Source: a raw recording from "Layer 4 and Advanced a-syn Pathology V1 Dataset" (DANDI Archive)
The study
Alpha-synuclein preformed fibrils, which seed Lewy-like aggregates, were injected into mouse primary visual cortex (V1), and neuronal calcium was imaged there in vivo, in layer 4 at 3-6 months and in other mice at a later stage.

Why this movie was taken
It is one of many runs collected to follow V1 activity after injection, not chosen for its content. Live Scnn1a-Cre:GCaMP8s mouse 1805, 5 months after injection; the file does not say whether it got fibrils or was a control. The run is labelled DG, read as drifting gratings; stimulus times are not stored. Two-photon imaging of GCaMP8s, mainly in layer 4 excitatory neurons: brighter when they fire; aggregates are not labelled. Left: fluorescence, fixed contrast. Right: same field, dF/F above each pixel's 30th percentile in the clip, black 0% to white +70%; fine speckle is noise, embossed edges are tissue motion. Recorded at 10 Hz, 4 raw frames averaged per movie frame (0.4 s); 150 frames, 0-59.6 s, an excerpt (raw frames 165-764 of 1500). Rigidly aligned (shifts up to 5 px) and smoothed; bleaching not corrected. Scale not recorded; the view may be rotated or mirrored.

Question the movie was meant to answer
Which cells in this V1 field change in calcium signal during the run, when, and are any changes shared between cells?

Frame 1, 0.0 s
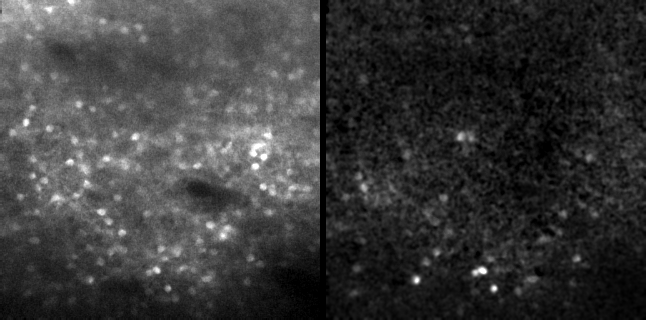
The cells here are mostly layer 4 excitatory neurons of mouse V1, the main cortical recipients of visual input from the thalamus. When one fires, voltage-gated channels admit calcium, GCaMP8s binds it and brightens, then dims as calcium is pumped out, so each soma reports its recent spiking. In healthy mouse V1, drifting gratings drive neurons tuned to orientation and direction, and neighbours often prefer different angles, so a given grating recruits a scattered subset. The study asks whether seeded alpha-synuclein alters this activity. The mouse's treatment is unknown, so nothing here can be assigned to pathology.

Right now the population is sparsely active. Dozens of labelled somata stand out from diffuse fluorescence, probably neuropil and out-of-focus cells, and the dark elongated gaps are probably blood vessels shading the tissue. Only a few cells are well above their own baseline: an adjacent pair and two isolated somata in the dim tissue away from the larger vessel, with weaker signals in another close pair and a few scattered cells. The bright cluster beside the vessel shows little dF/F, so its resting brightness probably reflects strong expression or steadily raised calcium. Whether the active cells are answering a grating or firing spontaneously cannot be told from one frame.

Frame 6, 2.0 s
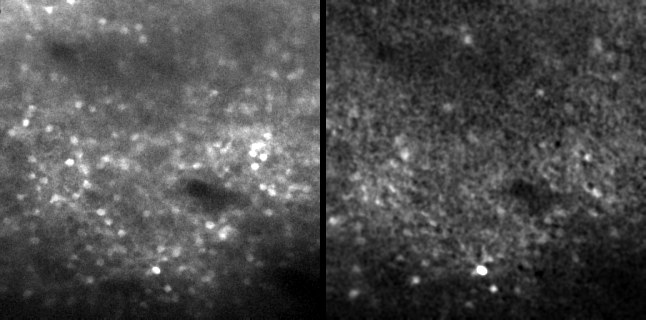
The network passes from a quiet spell into a shared rise in calcium. Until 1.2 s the cells active at the start dim together: the central pair fades to baseline, and the adjacent pair and two isolated somata weaken steadily. This is what calcium clearance and indicator unbinding should look like once firing slows. The diffuse signal between somata also sinks to its lowest, suggesting less activity in the surrounding axons and dendrites.

By 1.6 s that diffuse signal rises across most of the tissue, and by 2.0 s one member of the adjacent pair flares far above its earlier level while its partner does not, so the two are not locked together. A few other somata, including one in the middle of the labelled band, brighten modestly. Shared input, from a grating or a change in arousal, probably drives the rise. Embossed edges show the tissue shifted at the same time, perhaps as the mouse moved, so some of the diffuse change could be a shift in focus.

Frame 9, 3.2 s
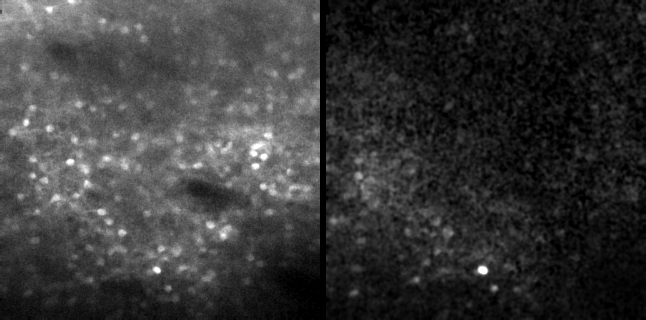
The shared activity proves brief: the diffuse signal, probably from axons and dendrites, peaks at 2.4 s about 28% above baseline, falls clearly by 2.8 s and is back near its opening level by 3.2 s, lower in the sparse tissue than in the labelled and lower tissue. Its fall within about 0.8 s fits a short burst of common input followed by calcium clearance. The vessel shadow rises proportionally as much as the tissue and looks dark in dF/F only because dim pixels are damped, so it gives no argument against a whole-field brightness or focus change. It does not argue against calcium either: in mouse V1, vessel lumens carry about 0.6 of the surrounding neuropil signal as contamination [PMC5519560].

Individual neurons do not all follow this course. The soma that flared at 2.0 s stays above the +70% display limit throughout while a nearby dimmer soma fades, so it is probably still spiking, although slow decay from a very large transient is possible. In the labelled group far from the vessel, one soma brightens by 2.4 s and keeps a weak signal, along with the neuropil around it, so recovery is uneven across the field.

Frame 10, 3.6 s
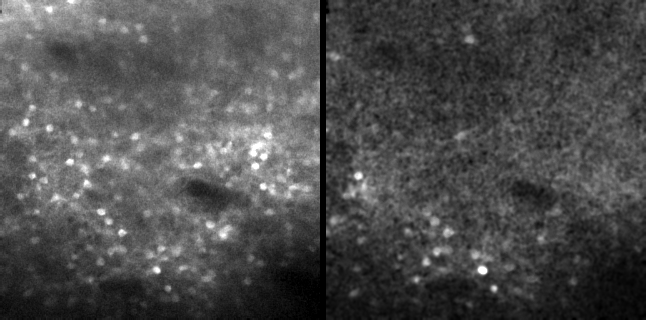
A second shared rise in calcium begins about 1.2 s after the first one peaked, so the network is being driven in repeated bouts. Within 0.4 s the diffuse signal, probably mostly from axons and dendrites, climbs from about 11% to 24% across the whole field. The rise is broadly proportional to resting brightness, about 22% in the brightest tissue and 30% over the vessel beside the cluster and in the dim lower edge. Stray light from a stimulus screen would add the same amount everywhere, so it cannot be the main source, but a whole-field change in brightness remains possible. Embossed edges are scarce, so tissue movement explains this rise less readily than the first.

Somata join selectively. Several around the persistently active cell brighten together, as does the soma that kept a weak signal in the labelled group far from the vessel, along with its surroundings. One isolated cell across the field also rises. The bright cluster beside the vessel again shows little somatic change. This pattern fits broad common input, perhaps a grating or an arousal change, pushing only some neurons to spike strongly.

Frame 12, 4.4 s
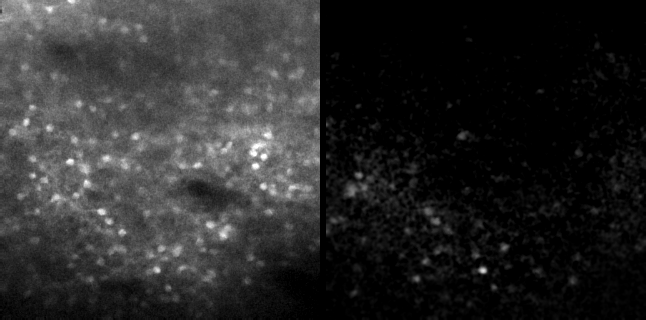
The second shared bout ends as quickly as the first. The diffuse signal, probably mostly from axons and dendrites, weakens by 4.0 s and is at or below baseline over most of the field by 4.4 s. This fits common input being withdrawn while calcium is cleared, although a focus shift could deepen so broad a dip. The decline is uneven: faint signal lingers around the labelled group far from the vessel, along the lower tissue and at the field edge beyond the bright cluster, perhaps reflecting local activity that outlasts the shared drive.

Somata recover on different schedules. The isolated cell across the field has nearly faded by 4.0 s, whereas the bright soma in the far labelled group holds until then and drops sharply by 4.4 s. The persistently active cell also dims clearly, probably because its spiking has slowed. That prompt drop after a long plateau favours continued spiking until about now over slow decay from one large transient.

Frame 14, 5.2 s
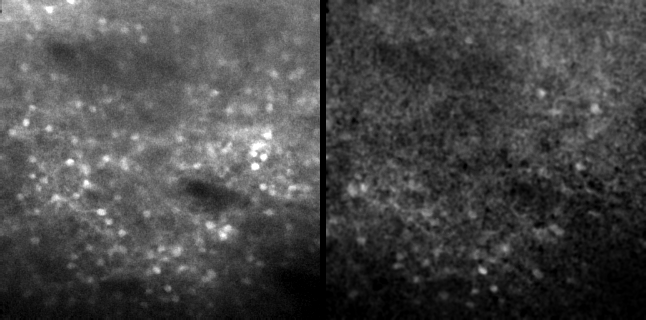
A third shared rise in calcium sweeps the field, about 1.6 s after the second began, and this time the tissue is no less still than usual. The diffuse signal, probably mostly from axons and dendrites, is near baseline at 4.8 s apart from a faint patch in the sparsely labelled tissue beyond the bright cluster, on the side away from the vessel. By 5.2 s it has risen about 21% across the field and is largest in the sparse tissue, at 26%, so that region is probably driven slightly earlier or harder. The vessel rises by a similar fraction, as expected if out-of-focus light follows the surrounding neuropil.

In that region, one soma that was faint at 4.8 s brightens and a second joins it by 5.2 s, while two neurons at the dim lower edge begin to climb. The persistently active cell holds only a modest signal. Common input therefore seems to recruit a partly different set of neurons this time. The labelled somata remain sharp, so displacement is an unlikely source of these single-cell differences, although a uniform change in brightness could add to the broad rise.

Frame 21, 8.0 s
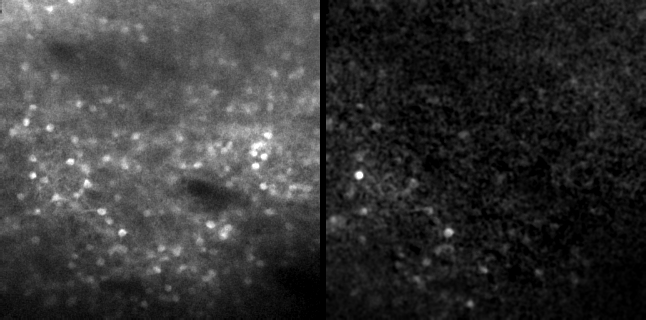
The third shared bout peaks and fades unevenly, and activity passes to a different set of neurons. The diffuse signal, probably mostly from axons and dendrites, reaches about 25% at 5.6 s, strongest in the far labelled group and lower tissue. By 6.4-6.8 s it has dropped there, to under 10% in the lower tissue, yet holds at 17-19% in the sparse tissue, so the regions part company as the bout ends. A soma in the far group flares at the peak and then dims over about 1.5 s. It keeps its round form, so it probably did fire.

Two neurons at the dim lower edge more than double their fluorescence at 5.6 s and stay raised throughout, the most sustained firing so far. By 7.2 s another soma in the far group is bright, and it is among the strongest in the field by 8.0 s. One lower soma, between that group and the persistently active cell, also holds its signal, while several weaker neighbours fade. A smaller broad rise, about 18% at 7.6 s, weakens by 8.0 s, yet both neurons stay bright, so they are probably still spiking on selective input, perhaps a preferred grating. The persistently active cell is now faint.

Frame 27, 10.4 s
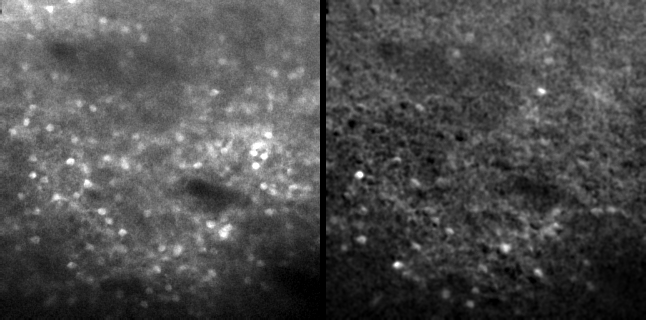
The network runs through a fourth shared bout and enters a fifth, and some neurons return while others take part only once. At 8.4 s the diffuse signal rises, more in the labelled and lower tissue than in the sparse tissue, and an isolated soma in the sparse tissue flares. By 8.8 s that soma has dimmed and a neighbour is brighter, while the diffuse signal concentrates around the far labelled group and the lower tissue. The lower soma that had held its signal decays over about a second from 8.4 s, so its spiking probably slowed; another soma peaks only at 9.2 s, so recruitment is staggered.

After a lull at 10.0 s, when mainly the sparse tissue stays above baseline, a strong rise at 10.4 s is largest there, near 29%, against about 20% in the labelled tissue. The isolated soma and the far-group soma brighten again together, suggesting shared input, while a previously quiet lower soma nearly doubles its fluorescence. Embossed edges mean a focus shift may add to this broad rise, which reaches the vessels too, but the compact, selective somatic flares are more likely spiking.

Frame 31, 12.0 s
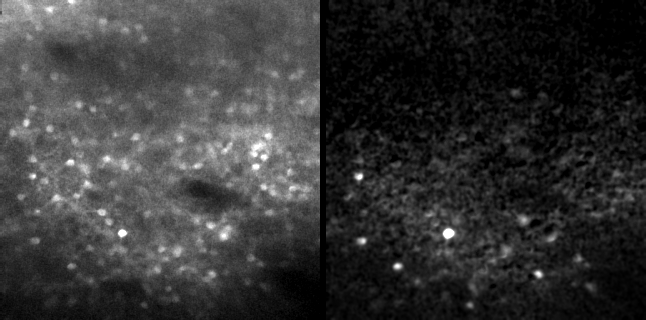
The fifth shared bout decays unevenly across the tissue while one neuron becomes strongly active on its own schedule. The diffuse signal, probably mostly from axons and dendrites, stays high through 11.2 s. It fades first in the sparse tissue, reaching 4% there by 12.0 s, but lingers at about 12% in the far labelled group and 20% in the lower tissue. The order differs between bouts: the third lasted longest in the sparse tissue, and the fourth began in the labelled and lower tissue. A wave crossing the cortex in one direction is therefore unlikely; the regions may receive input at different times, and a slight focus tilt could also contribute.

The isolated soma fades with its surroundings by 11.6 s. One lower soma triples its fluorescence at 10.8 s and loses half of that rise by 12.0 s; another doubles at 11.2 s and declines slowly, as the far-group soma holds. The lower soma that was active at 7.2-8.4 s is faint at 11.2 s and nearly doubles by 12.0 s as the shared signal falls. It thus fires strongly again about 4 s after its first episode. Sustained spiking on selective input, perhaps its preferred grating, probably drives this climb, and its round form argues against movement.

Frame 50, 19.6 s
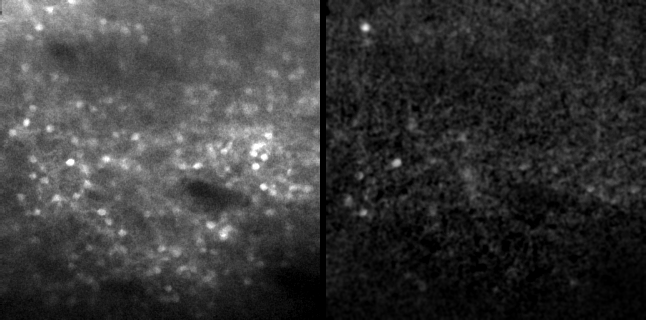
The network drops into a quieter spell and is then strongly recruited again. By 12.8 s the diffuse signal is about 12% below baseline everywhere, so common input has probably lapsed, although an equal dip over the vessels leaves room for whole-field dimming. Only modest rises follow at 14.0 s, mainly in the sparse tissue, and at 14.8 s. The lower soma that peaked at 12.0 s fades through 14.4 s, as expected if its spiking slowed and calcium was cleared. Its lower neighbours fade too, while two somata in the sparse tissue are active at 13.2 s and a soma at the lower edge of the far group fires from about 13.6 to 16.0 s.

By 17.2 s the diffuse signal is high almost everywhere, with some tissue movement. A different far-group soma and a distant one at the sparse tissue's edge are both bright. They stay bright at 18.4 s after the shared signal falls; by 19.6 s the far-group cell has roughly halved and the distant one is only slightly dimmer, so they may share the onset of their input but not its end. A hazy patch between the far group and the nearby vessel also outlasts the bout, perhaps local neurites or an out-of-focus cell. A weak, broad rise at 19.6 s recruits few somata.

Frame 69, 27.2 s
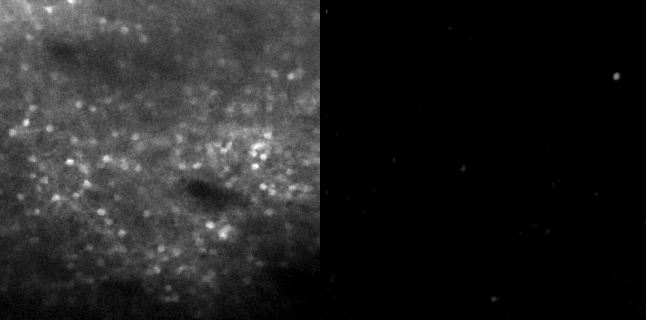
The network goes through another broad recruitment and then falls nearly silent, while individual neurons keep their own timing. At 20.8 s the diffuse signal is limited mainly to the labelled band, and the far-group soma still weakly active at 19.6 s brightens again, so its spiking probably increased ahead of the wider rise. By 22.0 s the signal covers the field at about 19%, vessels included. It then withdraws from the sparse tissue but lingers in the far and lower labelled tissue at 23.2 s, as in the fifth bout.

The far-group soma dims from 23.2 s and is gone by 26.0 s. A soma at the lower edge roughly doubles its fluorescence from 22.0 s and outlasts it, while one in the sparse tissue is active only at 22.4-23.6 s. One of the central pair seen at 0.0 s gives small transients at 12.4, 16.0, 20.0 and 24.0 s, a regular 4 s spacing that suggests a repeated stimulus. After a weak broad rise at 26.0 s, almost everything is below baseline by 27.2 s, yet the soma beyond the bright cluster that fired at 13.2 s is clearly active again. The somata remain sharp, so loss of focus is unlikely, and that neuron is probably firing on selective or spontaneous input.

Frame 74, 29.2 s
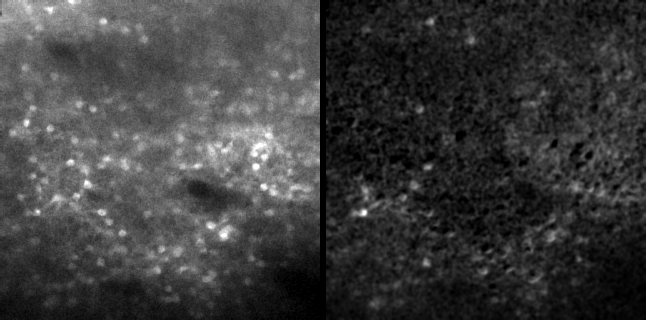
The network makes a brief recovery from silence, then enters a stronger shared bout that movement partly obscures. A diffuse rise of about 10% covers most of the tissue at 27.6 s and is nearly gone by 28.4 s. The soma that was active alone beyond the bright cluster dims as this rise begins, so its firing probably ended independently of the shared input.

At 28.8 s the diffuse signal, probably mostly from axons and dendrites, returns first in the far labelled group and lower tissue, then reaches the sparse tissue by 29.2 s. The fourth bout also began on the labelled side, whereas the third and fifth were led by the sparse tissue, so neither region consistently drives the other.

A compact far-group soma flares at 29.2 s and probably spiked. In the bright cluster, somata fall below baseline while their surroundings rise and edges emboss; displacement or blur explains this better than silencing, and probably inflates the local diffuse rise.

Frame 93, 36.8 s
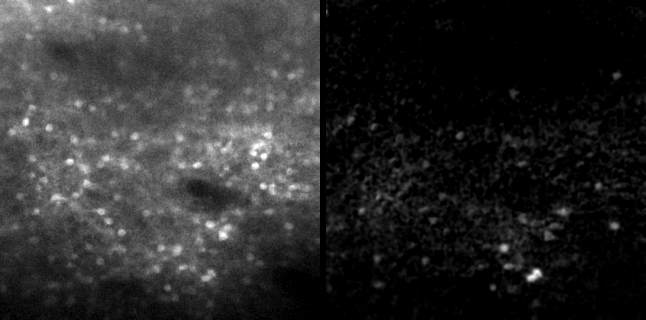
The shared bout peaks and then gives way to staggered firing that recruits more somata than any earlier episode, before common input probably lapses again. At 30.4 s the diffuse signal is high almost everywhere and, unusually, strongest around the bright cluster, where two compact somata flare. The cluster is therefore not inactive despite its earlier low dF/F. A close pair at the edge of the sparse tissue also brightens together and stays active at 31.6 s, suggesting shared input or similar tuning.

As the shared signal drops at 32.0 s, the central-pair neuron gives its largest transient, again close to a multiple of 4 s from its earlier ones. By 32.8 s a soma just beside the cluster saturates, as do two adjacent lower ones. Tissue movement recurs and inflates the count, but the cluster-side soma stays bright and compact to 34.4 s, so it probably fired. The far-group soma dims by 32.4 s and is bright again by 34.0 s, as expected from renewed spiking, though displacement may contribute.

Broad activity subsides by 35.6 s, and at 36.8 s the sparse tissue is below baseline. One of the lower pair, which never fully faded, brightens again with a different close neighbour, probably on selective or spontaneous input.

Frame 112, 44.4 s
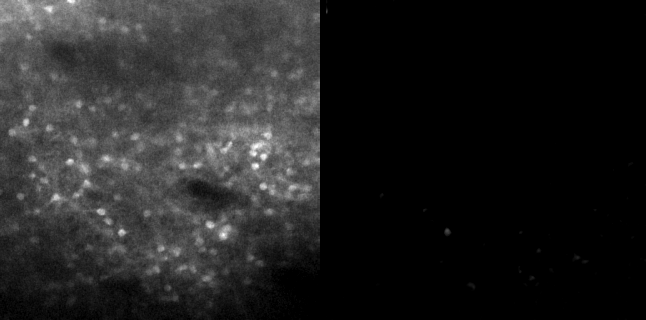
The network falls into near-silence three times, at 37.6, 40.4-40.8 and 44.4 s, and the diffuse activity that returns between these lulls changes region. At 38.0-39.2 s a weak diffuse signal covers much of the field, while the lower pair is dimmer than at 36.8 s, though still active. A lower soma near the pair and one in the bright cluster brighten by 38.8-39.2 s, before almost everything drops below baseline.

By 42.0 s the diffuse signal, probably mostly from axons and dendrites, is about 16% up in the sparse tissue while the lower and far labelled tissue stays at or below baseline. The same cluster soma is raised again at 42.0 s, so it probably fired repeatedly. By 43.6 s the rise is field-wide, and at 44.0 s only the lower tissue keeps it, so sparse and lower tissue take turns within about 2 s. Regional input could cause this, but so smooth a gradient could also reflect a tilt in focus.

At 44.0 s the lower neuron that peaked at 8.0-8.4 and 12.0 s fires again, and it is the only soma still faintly visible at 44.4 s. Lapsed common input is likely, but a drop this uniform, even over the vessels, may include reduced overall brightness.

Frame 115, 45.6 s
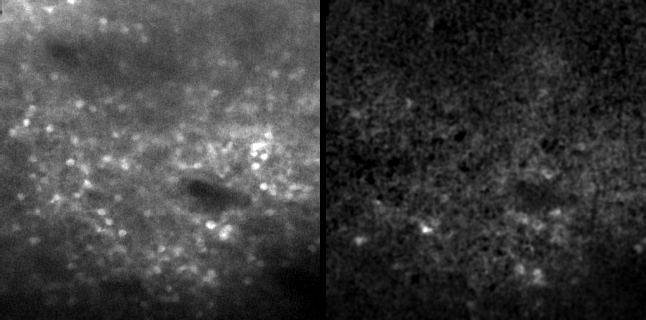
The network climbs out of its deepest lull into a moderate shared rise. At 44.8 s the whole field, vessels included, is about 17% below baseline, and even the lower soma visible at 44.4 s is gone. By 45.2 s the diffuse signal, probably mostly from axons and dendrites, returns in the lower and labelled tissue, and by 45.6 s it reaches the sparse tissue too. This repeats the 28.8 s order. The vessel beside the cluster rises at least as much as the tissue, so recovery from a whole-field dimming may account for part of the rise.

Recruitment is again selective, which uniform dimming cannot explain. The lower soma that was faint at 44.4 s reappears weakly at 45.2 s, but by 45.6 s a neighbour on the side of the far group is much brighter, so that neighbour probably spikes on input the first does not share. An isolated soma toward the field edge and two other lower somata also brighten. Several bright-cluster and far-group somata stay below baseline; slight displacement or blur is a likelier cause than silencing.

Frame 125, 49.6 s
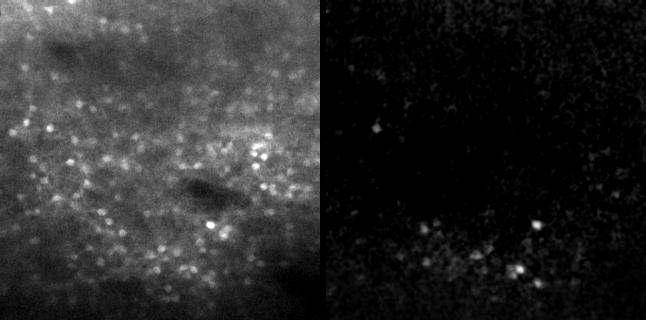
The shared rise ends while a few neurons keep firing. The diffuse signal, probably mostly from axons and dendrites, stays moderate through 47.6 s, then falls close to baseline by 48.4 s. Common input has probably lapsed, although a focus or brightness change could add to so broad a drop.

By 46.4 s a soma at the vessel's margin has flared, along with the two lower somata that were only modest at 45.6 s. The vessel-side soma dims gradually after 47.6 s but remains clear at 49.6 s, so its spiking probably tapers off rather than stopping abruptly. The bright lower soma next to the far group fades by 47.2 s. Another soma across the labelled band flares only at 47.6-48.0 s and drops by 48.4 s.

A further weak broad rise, about 9%, comes at 49.2 s and contracts to the lower tissue by 49.6 s. The lower soma near the far group and the two active lower somata brighten again with it, so this small shared input still reaches neurons that fired earlier. Their compact form argues for renewed spiking, while the regional contraction could include a focus tilt.

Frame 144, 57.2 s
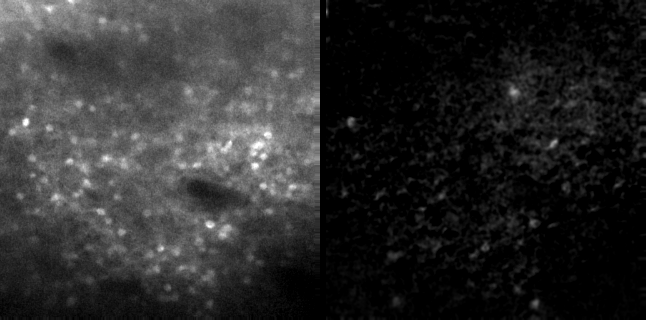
The shared rises shrink to about 10% or less for most of this stretch, and weak diffuse activity, probably in axons and dendrites, shifts between regions. Small broad rises at 50.4, 51.2 and 54.4-55.2 s still cover most of the field, but the sparse tissue leads at 50.4 s, the lower tissue holds alone at 52.0 s, and after near-silence at 53.6 s a stronger lower rise at 55.6 s lingers there at 56.0 s. Comparable turn-taking between sparse and lower tissue occurred about 2 s apart at 42.0-44.0 s. Across the run the regional difference does not track tissue displacement, so regional input is somewhat likelier than a focus tilt, though a pure change of depth could escape this check.

Single neurons are firmer evidence. The vessel-side soma keeps fading and is gone by 53.6 s, when the somata are still sharp and one neuron at the field edge fires almost alone. As it dims, its neighbour, active before at 13.2 and 27.2 s, brightens by 54.4 s, so they probably spike independently. The lower neuron that fired at 8, 12 and 44 s is active at 52.0 s and strongly at 56.0 s, silent between. Its episodes keep falling on multiples of 4 s, which suggests a repeated stimulus.

At 57.2 s diffuse signal reappears beyond the bright cluster with one compact active soma. Edge distortion makes the elongated cluster signal probably displacement.

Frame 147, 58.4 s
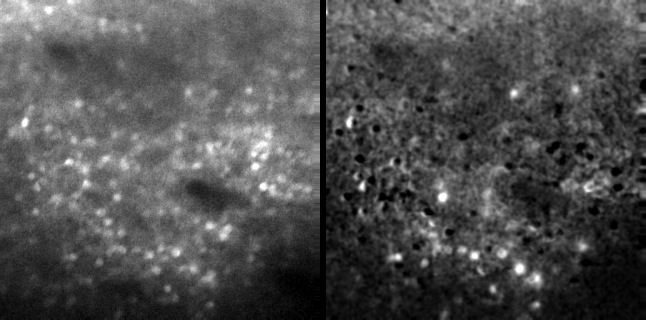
The network enters another broad recruitment, but the focal plane probably shifts as it strengthens. The diffuse signal, probably mostly from axons and dendrites, is about 9% at 57.6 s and reaches 23% in the sparse tissue by 58.0 s, twice the rise elsewhere. By 58.4 s it exceeds 20% in most of the labelled and lower tissue too, and is almost as large over the vessels, so neither calcium nor a whole-field change can be excluded as part of it.

The best evidence for spiking comes from somata that brighten before the strongest distortion. The neuron beyond the bright cluster intensifies by 57.6 s and stays bright, as does one at the far field edge. A soma between the far group and the vessel climbs steadily to saturation, while another in the sparse tissue peaks at 58.0 s and then dims, so their timing differs.

Several lower somata appear bright together only at 58.4 s, just as many labelled somata leave dark holes and the fluorescence shows altered cells. Real co-activation is possible, but some may simply have moved into focus; in V1 of running mice, depth shifts of up to 5 µm are common [PMC7318612]. The holes probably mark displaced cells rather than silenced ones.

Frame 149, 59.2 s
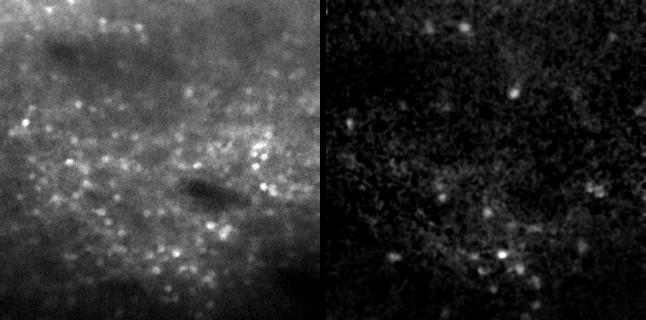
The broad recruitment collapses within 0.8 s as the tissue moves back toward its usual position, leaving a scattered set of active neurons. The diffuse signal, probably mostly from axons and dendrites, halves by 58.8 s and is only about 7% above baseline by 59.2 s. The somatic holes largely fill over the same interval, supporting displacement rather than silencing. Common input probably lapsed, but refocusing may account for part of the drop.

Several lower somata remain compact as focus recovers, so their co-activation was probably at least partly real. One climbs to become the brightest in the field while its neighbours fade, suggesting continued spiking on selective input. The neuron beyond the bright cluster also persists, whereas the one between the far group and vessel falls sharply from saturation.

Two somata near the sparse tissue's outer edge, which rose with the shared signal, stay bright as it ends and so stand out further from their surroundings. Single neurons can thus outlast the broad input, although without stimulus times neither can be tied to a particular grating.

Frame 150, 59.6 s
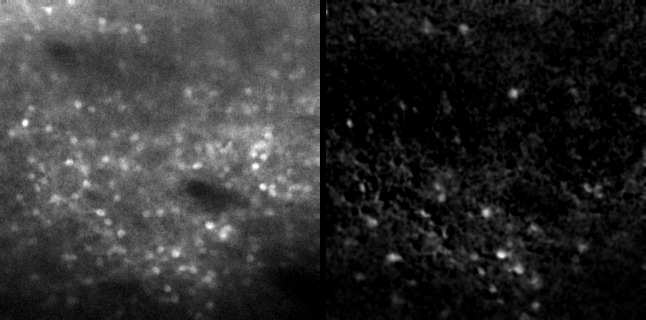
Common input probably remains low as the excerpt ends, while a few neurons keep firing. The diffuse signal has not recovered and falls slightly further in the sparse tissue. The brightest lower soma and a close neighbour stay well above baseline, and another soma between them and the vessel brightens slightly, so selective spiking probably outlasts the shared bout. The two outer-edge somata now dim together, consistent with brief shared input. The neuron beyond the bright cluster also weakens, as expected if its firing slows and calcium is cleared.

In the far labelled group, dark holes and thin crescents return, so tissue movement resumes and the new bright spots there are not secure evidence of firing.

Over the minute, V1 showed repeated broad rises, probably partly neural, with varying subsets of somata. A 4.0 s rhythm runs through the diffuse signal, most clearly in the sparse tissue, and through a few somata, but not through tissue displacement. Regular grating presentation is its likeliest cause, though no single response can be matched to a grating and no alpha-synuclein effect can be identified.

